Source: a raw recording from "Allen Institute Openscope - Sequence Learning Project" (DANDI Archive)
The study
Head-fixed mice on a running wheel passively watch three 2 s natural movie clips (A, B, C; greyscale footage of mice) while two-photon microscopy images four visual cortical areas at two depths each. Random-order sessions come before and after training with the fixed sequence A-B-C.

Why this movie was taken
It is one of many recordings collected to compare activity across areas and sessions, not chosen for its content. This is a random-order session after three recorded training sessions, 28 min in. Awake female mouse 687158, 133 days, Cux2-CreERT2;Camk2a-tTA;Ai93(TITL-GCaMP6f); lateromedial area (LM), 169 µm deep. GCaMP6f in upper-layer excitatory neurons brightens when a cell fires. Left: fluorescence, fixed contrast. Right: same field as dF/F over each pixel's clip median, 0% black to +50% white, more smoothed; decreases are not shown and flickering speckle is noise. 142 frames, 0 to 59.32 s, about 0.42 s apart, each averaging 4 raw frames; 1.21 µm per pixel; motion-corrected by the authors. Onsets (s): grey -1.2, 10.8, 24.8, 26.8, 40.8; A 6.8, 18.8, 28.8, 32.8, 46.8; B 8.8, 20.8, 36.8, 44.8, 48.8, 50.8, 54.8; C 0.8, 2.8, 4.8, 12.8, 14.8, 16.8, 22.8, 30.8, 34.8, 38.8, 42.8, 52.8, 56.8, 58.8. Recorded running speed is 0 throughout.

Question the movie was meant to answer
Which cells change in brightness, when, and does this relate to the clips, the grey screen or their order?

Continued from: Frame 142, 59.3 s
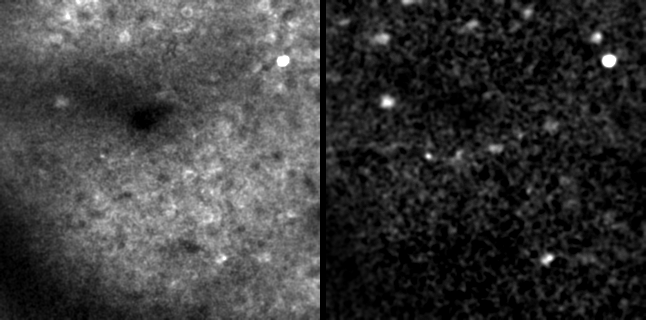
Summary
Layer 2/3 pyramidal neurons in LM fired sparsely. Spike bursts opened calcium channels and brightened GCaMP6f for about 0.5 to 1.5 s before calcium cleared, so activity kept passing between small groups. Several single cells recurred at fixed points in a clip. A cell below the shadow fired in the first 0.6 s of all five A's (7.2, 18.9, 29.0, 33.2, 47.1 s), with an upper-right partner in four. A left and a right cell fired early in C, the left clearly in 10 of 14 and the right in 8 (both at 1.3, 3.4, 5.0, 43.3 and 53.4 s), but not at 23.1 or 31.1 s. A left-edge cell followed mid-C (44.2, 54.3 s, weaker in four earlier C's). A lower and a lower-right cell fired as the last four B's ended (46.7, 50.9, 52.6 to 53.0, 56.8 s), but not the first three. Sustained grey was nearly silent (26.5, 41.7 s), though cells fired about 1 s into it (25.7 s) and parts of B and C were equally quiet. The tissue held within about 0.3 µm and no focus change was evident, so the field-wide haze changes are probably neuropil activity.

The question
Partly. Which cells brighten, and when, is clear for strong bursts. Clip content is best supported by the early-A cell: five A's of five and no other clip. The early-C pair and the end-of-B cells are consistent but less regular. Other recordings of the same field support these matches: the day before, the early-A cell fired in all five full A's and the lower cell around the end of most B's, whichever clip or grey came next. Not all tuning was exclusive: that day the left early-C cell also fired early in three B's. No cell proved grey-specific. Order is not answered: the trained A-B-C appears once (18.8 to 24.8 s), its C left the early-C pair silent, but so did other C's, and no pre-training recording was compared. Running was zero, so locomotion cannot explain the bursts.

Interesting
First, the lower neuron's end-of-B bursts were absent in three B's, then present in four, while the whole field became about twice as active. Its gain probably drifts with arousal or network state; in V1, movie responses keep their timing while their gain changes across weeks (PMC8397750). Each sample averages about 0.4 s, so late-B drive and B's offset are not separable. Moderate confidence. Test: extract its trace across all B's with pupil size, at full frame rate.

Second, its dendrites brighten with the soma and fall to about a fifth within 0.4 s (50.9 to 51.3 s), before the soma visibly fades. Strong bursts probably carry spikes back into dendrites, where thin processes may clear calcium faster. Confident about the dendritic fall, less about the comparison, since the soma saturates the display and dendrites are dim. Test: the unclipped data, with patch recording to count spikes.

Third, close neighbours follow different moments: at upper right an early-A cell lies about 12 µm from the right early-C cell, and a late-C cell about 30 µm from it (54.7, 58.5, 59.3 s). They probably receive different inputs. Confident they are distinct cells, less about the late-C tuning. Test: map their receptive fields and replay clip segments in shuffled order.

